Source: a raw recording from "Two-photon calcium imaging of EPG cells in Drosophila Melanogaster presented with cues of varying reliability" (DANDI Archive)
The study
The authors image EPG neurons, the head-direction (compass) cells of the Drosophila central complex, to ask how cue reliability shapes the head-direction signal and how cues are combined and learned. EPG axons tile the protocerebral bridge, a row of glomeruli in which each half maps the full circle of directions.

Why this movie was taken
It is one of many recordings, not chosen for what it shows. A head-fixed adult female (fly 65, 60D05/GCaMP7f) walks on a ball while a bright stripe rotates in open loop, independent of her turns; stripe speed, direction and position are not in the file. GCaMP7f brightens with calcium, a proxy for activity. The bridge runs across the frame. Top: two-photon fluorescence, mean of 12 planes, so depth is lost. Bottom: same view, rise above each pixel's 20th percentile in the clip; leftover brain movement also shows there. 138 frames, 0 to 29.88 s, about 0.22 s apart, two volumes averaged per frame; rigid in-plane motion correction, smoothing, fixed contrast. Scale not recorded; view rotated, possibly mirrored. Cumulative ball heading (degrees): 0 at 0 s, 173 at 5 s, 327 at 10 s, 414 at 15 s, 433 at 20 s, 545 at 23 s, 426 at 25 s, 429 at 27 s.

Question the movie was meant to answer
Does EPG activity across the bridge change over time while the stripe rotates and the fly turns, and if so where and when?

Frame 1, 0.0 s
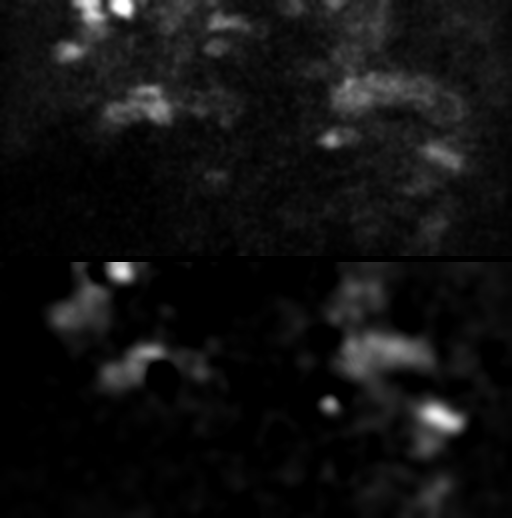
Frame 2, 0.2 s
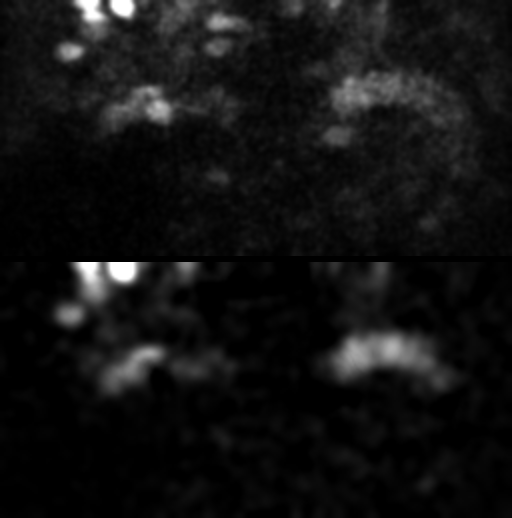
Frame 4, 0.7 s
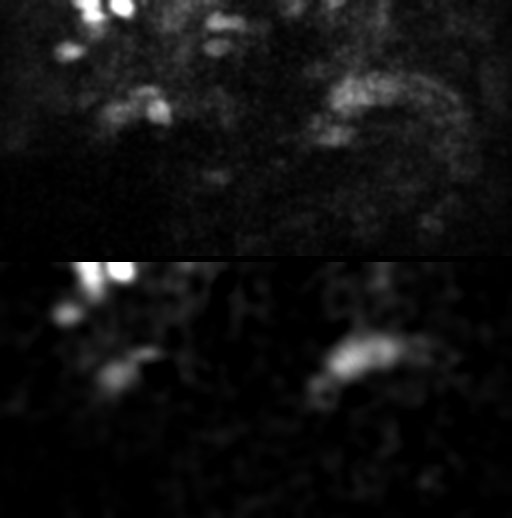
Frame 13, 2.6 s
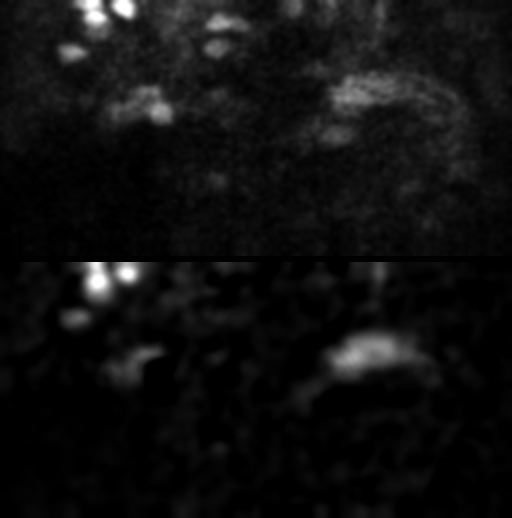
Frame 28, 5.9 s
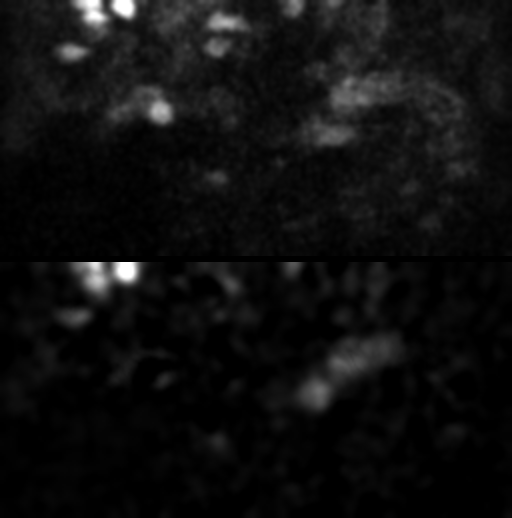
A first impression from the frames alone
The bump moves the same way whenever net heading is steady, as if a constant drift opposes the turning signal. Frames plus the heading trace: heading barely changes at 10 to 12 s, 16 to 18 s and 25 to 27 s, and in all three epochs the bump ends up displaced in the same direction along the bridge, by roughly a glomerulus or more. Conversely, it stays nearly fixed from 12.4 to 14.4 s, within a period (12 to 15 s) when heading rises by about 80°, and hovers over the first 5 s while heading gains 173°. Known: vision and self-motion both drive EPG cells. Inference: turning moves the bump one way while another input, plausibly the open-loop stripe, moves it the other way, and the two sometimes cancel. A stationary bump here would then reflect balanced conflict rather than rest.

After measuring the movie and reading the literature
Fly compass mostly creeps one way between turns
In one 30-second recording of one fly, the internal compass signal tends to move against the direction of her turns' net count and to creep the other way in most moments when she holds still (6 of 8 two-second windows), but no test available here shows that the rotating stripe causes the creep.

First, what could not be tested. Whether the stripe causes this drift needs the logged stripe motion, a reversed stripe, or darkness in the same fly; none is available. The substitute, searching this movie for a pull at a stripe frequency, was negative (p 0.52 and 0.60), though it finds a 94 degrees per second drive in fly 64.

What is seen, in one 30-second excerpt of one fly: the bump of compass activity moves along both bridge halves. In the three named quiet epochs, three of three, it shifts the same way in both halves by 38 to 121 degrees with heading changing 7 degrees or less, also without bright static spots. It is nearly still at 12.4-14.4 s while heading climbs about 45 degrees.

'Whenever' is too strong. Of eight overlapping low-turn windows, six go that way and two slightly the other way. A shuffle of quiet seconds is not significant (p about 0.11).

Regression gives about 0.64 degrees of bump motion against each degree of turning, as self-motion updating predicts, plus +13 degrees per second in the right half (interval 4 to 22); in the left the interval touches zero. The right value survives removal of any five seconds and a lag model, although two of three epochs follow opposite turns. The turn relation holds in both halves in only one of five other movies, and in one half in two more.

Could data handling produce it? Twelve planes are averaged, the left outer bridge is poorly seen, and heading is sampled once per second. Both halves shifting together argues against brain movement as the main cause, but regressing off-bridge brightness out weakened the turn slope while leaving most of the creep. The 30-second excerpt, with nearly all turns one way, could create a lopsided drift.

The cause is untested. The paper's stripes turn at 30 to 200 degrees per second, so this creep is not stripe following. Simulation shows a stronger landmark pull could yield such a drift, but the fitted pull yields under 2 degrees per second. The same fly's second clip shows no clear drift, though the difference is not significant. Compass drift in darkness is documented, and models with connectivity asymmetry produce it.

The nearest paper is the source itself, which reports visual and self-motion conflict; its open-loop figure was not available. I judge this a modest case of known conflict and drift: about 40% that the stripe contributes substantially, 35% imperfect integration, the rest lag, chance or imaging.

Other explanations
1. Imperfect path integration (left/right gain asymmetry, compass drift, ball-tracking bias), about 35%. For: drift in darkness is documented for this circuit; nearly all turns here go one way, so asymmetry and drift cannot be separated. Against: no clear intercept in the same fly's other clip (+1.3), though its CI includes the main value.

2. Delayed response to preceding turns, about 10% as main cause. For: 2 of 3 epochs follow opposite turns (-29 deg at 15-16 s; -119 at 23-25 s); one-second-lag term right -0.26 +/- 0.16; the quiet bins not preceded by an opposite turn are smaller on the right (+7 to +27, 4 of 4 positive) and 3 of 4 on the left. Against: intercept +15.9 +/- 5.9 with lags included; 10-12 s follows no such turn.

3. Chance or selection from a 30-s excerpt, about 10%. For: shift p about 0.11; 2 of 8 windows go the other way. Against: right intercept survives every 5-s deletion.

4. Brain movement, focus, depth averaging or display processing, about 5% as main cause. For: off-bridge spots vary up to 32%; nuisance regression weakens the turn slope. Against: both halves shift together (r 0.81); epoch shifts persist without static blobs.

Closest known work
Nearest: PMC12321575 (opened, passages): same dataset; EPG bump under visual/self-motion conflict, following the cue in some flies and heading in others. What is left as new: only that, in 1 clip of 1 fly, the bump creeps slowly one way in most quiet moments without following the stripe; its cause is untested.

PMC5440168 (opened, passages): P-EN neurons move the EPG bump with turns in darkness, with slow drift away from heading. Differs: no rotating stripe.

PMC9286743 (opened, passages): ring-attractor model; connectivity asymmetry or noise makes the bump drift, impairs low-speed gain, side-biases errors. Differs: model, no imaging.

PMC12724720 (opened, passages): landmark (ER) and self-motion (PEN) pathways jointly update the bump. Differs: closed loop and dark, about plasticity.

PMC10522332 (abstract opening only, in search): flies turn with rotating patterns and can reverse over seconds; about behaviour, not EPG.

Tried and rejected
- Stripe-frequency pull in the main movie: no peak beats surrogates. Positive control: the same scan recovers +94 deg/s in fly 64. A 185-188 deg/s line appears in the spectra of fly 66 and fly 65's other clip, but their velocity fits are not significant (p 0.12 and 0.25; 0.50 and 0.58).
- Calcium lag as full explanation: intercept survives.
- Hidden 360-degree wrap: no discontinuity on the right in most settings (34 deg largest step at the default; up to 107 in the 30th-percentile settings). On the left, steps up to 172 deg occur in some settings, so left net displacement is not reliable.
- Static bright spots on the bridge path: removing them leaves 3 of 3 epochs positive in both halves.
- Off-bridge nuisance regression: creep mostly remains, turn slope does not; reported against my reading.
- Fly 62's 22 deg/s best fit beats surrogates but is not a published stripe speed; not used.
- My earlier statement that turn-opposed motion repeats in 2 of 5 movies was too generous: both halves in 1 of 5 only.
- Among search results I saw no other paper on open-loop stripe rotation in fly EPG cells; the search covers open papers only.

